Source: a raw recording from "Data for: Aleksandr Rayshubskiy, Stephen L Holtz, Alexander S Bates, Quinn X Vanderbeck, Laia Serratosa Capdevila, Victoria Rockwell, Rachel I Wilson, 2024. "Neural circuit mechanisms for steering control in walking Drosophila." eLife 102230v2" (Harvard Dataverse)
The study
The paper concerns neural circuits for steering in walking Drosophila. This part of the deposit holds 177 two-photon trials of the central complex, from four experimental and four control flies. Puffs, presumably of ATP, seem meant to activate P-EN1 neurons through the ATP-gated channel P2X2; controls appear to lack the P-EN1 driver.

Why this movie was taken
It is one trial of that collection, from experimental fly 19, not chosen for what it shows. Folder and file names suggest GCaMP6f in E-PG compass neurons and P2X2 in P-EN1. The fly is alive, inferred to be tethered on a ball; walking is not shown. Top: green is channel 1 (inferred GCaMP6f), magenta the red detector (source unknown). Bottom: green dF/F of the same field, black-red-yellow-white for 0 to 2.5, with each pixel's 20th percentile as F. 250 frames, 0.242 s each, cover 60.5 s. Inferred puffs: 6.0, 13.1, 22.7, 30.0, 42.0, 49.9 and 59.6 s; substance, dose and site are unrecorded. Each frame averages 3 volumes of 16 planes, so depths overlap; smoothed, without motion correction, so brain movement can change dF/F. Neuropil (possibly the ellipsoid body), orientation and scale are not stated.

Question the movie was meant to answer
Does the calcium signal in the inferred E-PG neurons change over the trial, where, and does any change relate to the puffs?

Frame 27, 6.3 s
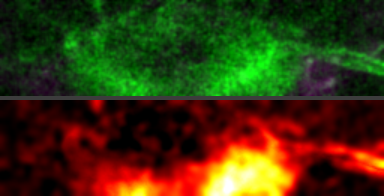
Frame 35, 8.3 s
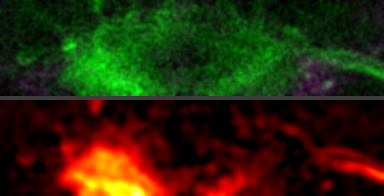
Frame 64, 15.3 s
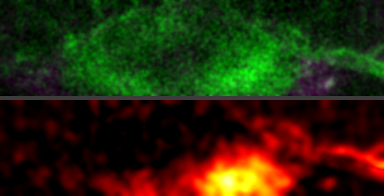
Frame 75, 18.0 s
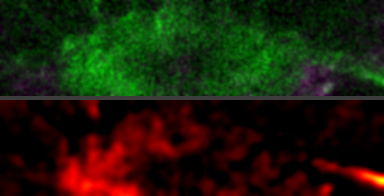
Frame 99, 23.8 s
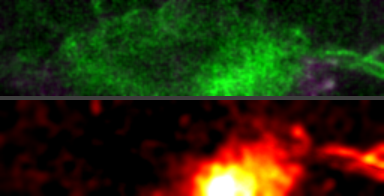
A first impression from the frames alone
E-PG bump lands on the same wedges after each inferred puff, wherever it started. After the first six inferred puffs, E-PG calcium concentrates low on the bundle-side flank within about a second (6.3-6.8, 13.6, 23.1-24.1, 30.9-31.1, 42.5-43.0, 50.3-50.8 s), in raw fluorescence as well as dF/F. The seventh gives a weak version at 60.5 s. The background idea, P-EN1 cells shifting the bump by an angular offset, predicts that the endpoint depends on the start. Here start positions differ widely but endpoints converge, and the fifth transfer skips the low opposite flank. I infer that P2X2 drive to a subset of P-EN1 cells may write a location into the compass, as a strong local input would. Limits: most puffs began from similar places, puff times are inferred, and a stereotyped startle turn is not excluded.

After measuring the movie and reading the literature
Each puff resets fly compass to one spot
In two flies, 15 of 16 brief puffs meant to excite turn-signalling neurons brought the compass signal to nearly the same place, wherever it had been, but the study's authors already say in their Methods that it tended to jump to the same location.

What could not be tested comes first. Neither pipette position nor P-EN1 activity varies or is visible in these movies, and ball rotation is absent. So the landing can be measured, but its cause is inferred.

E-PG neurons carry heading as a bump of calcium around the ellipsoid body; P-EN1 neurons normally rotate it as the fly turns. The first reader saw that puffs onto P-EN1 cells bring the bump to one place. In four experimental movies from two flies, 15 of 16 puffs end within 30 degrees of one angle. Two began there already, leaving 13 of 14 informative. In the main movie all seven do so, from starts spread widely, though the seventh rests on one frame.

Within movies, without that seventh puff, a fixed landing leaves 11-15 degrees of error and a fixed rotation 40-48. The end-on-start slope is -0.05 to 0.10 under four normalisations, with intervals that exclude 1. My first comparison, 91 against 13 degrees, pooled jumps across movies and overstated the gap. Peaks roughly double or more after puffs 1-6, but not after puff 7.

Against the reading: one of 16 puffs missed. Clustering in fly 19 trial 20 is not significant (p 0.056-0.093), and in fly 17 trial 23 it is significant under two of four normalisations. One of seven control puffs was followed by a bright jump to a similar angle, and the control bump is often there anyway, as it is in the unpuffed fly 19 trial. The red channel rises by 2-6% after main-movie puffs 1-6. Only one control trial was opened, and puffs were timed by hand.

Could processing have made it? Depth projection, 0.24 s averaging and a cropped lower ring limit the exact angle, and can make a fast sweep look like fading and regrowth. I therefore do not claim a jump without passage. They do not readily produce puff-locked landing, which persists in fly 17 with almost no movement.

The likely reason is that a fixed pipette excites the same P-EN1 cells each time, feeding the same wedges. A genuine turn is less likely but open without ball data.

The finding is already in the source paper: its Methods say the bump 'tended to jump to the same location in every trial' and that this was used to time puffs. Nearby, PMC9286743 describes earlier work in which local stimulation of compass cells moves the bump to the stimulated place, with jumps for large shifts. What is left is quantification. I score it real, with its mechanism untested, and already reported.

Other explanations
1. Fixed rotation: disfavoured; slope intervals exclude 1 under all four normalisations. About 4%. Bootstrap treats puffs as independent though they come from 2 flies.
2. Real turn or startle: cannot be tested here without ball data. Lands too fast and too uniformly for it, and the paper's compensatory turns usually come 1.0-1.5 s after the jump, but one control puff was followed by a similar jump. About 5%.
3. Movement, dye or processing: about 2%. Fly 17 moves 0.6 px or less per frame around puffs and shows it. Red rises slightly, so some dye, bleed-through or motion at the puff is not excluded, but red change is only 0.8-2.3% in fly 17, where green in the ring rises 45-75%.
4. Favoured or optically bright place: about 4%. In the control, the bump is near this angle 48% of the time outside puffs, and brightly; in the fly19 no-puff trial also 48%. In puffed experimental movies it is 9-21%, and spontaneous visits there are dimmer than nearly all puff-evoked ones.
5. Hand timing: the authors timed puffs to obtain large jumps, so starts are selected and the time-shift null is imperfect.

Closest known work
PMC12279373 (opened): same experiment, same observation in words. Left over: only the start/end slope and amplitude gain, not found in the passages read.
PMC9286743 (opened at passages): describes Kim et al. 2017, where local optogenetic stimulation of compass cells makes the bump jump to the stimulated place, smoothly for short and by fade-and-grow for large shifts; its model bump is larger during stimulation. Same place-setting behaviour, by direct drive to compass cells rather than through P-EN1.
PMC5440168 (opened at passages): P-EN activation excites E-PG cells in dissected brain; no landing position in the passages read.
PMC10881397 (opened at passages): ATP/P2X2 on PFL2 cells; different cells and readout.
PMC10881393 (opened at passages): FC2 stimulation sets goal angles; different population.
Green et al. 2019, the cited source of the procedure: not found, not read. Kim et al. 2017: not read directly.

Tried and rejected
Fixed rotation: disfavoured. The earlier 91 against 13 deg comparison pooled jumps across movies and overstated the contrast; within-movie it is 40-48 against 11-15. Motion, saturation (0.02% of pixels) and normalisation as sole cause: rejected. Fade-and-grow as distinct from a fast sweep: not established, since each frame averages 3 volumes (0.24 s) and the ring's lower edge is cropped. Same absolute angle in both flies: dropped. Not runnable here: pipette movement, P-EN1 imaging, ball tracking, all 177 trials.

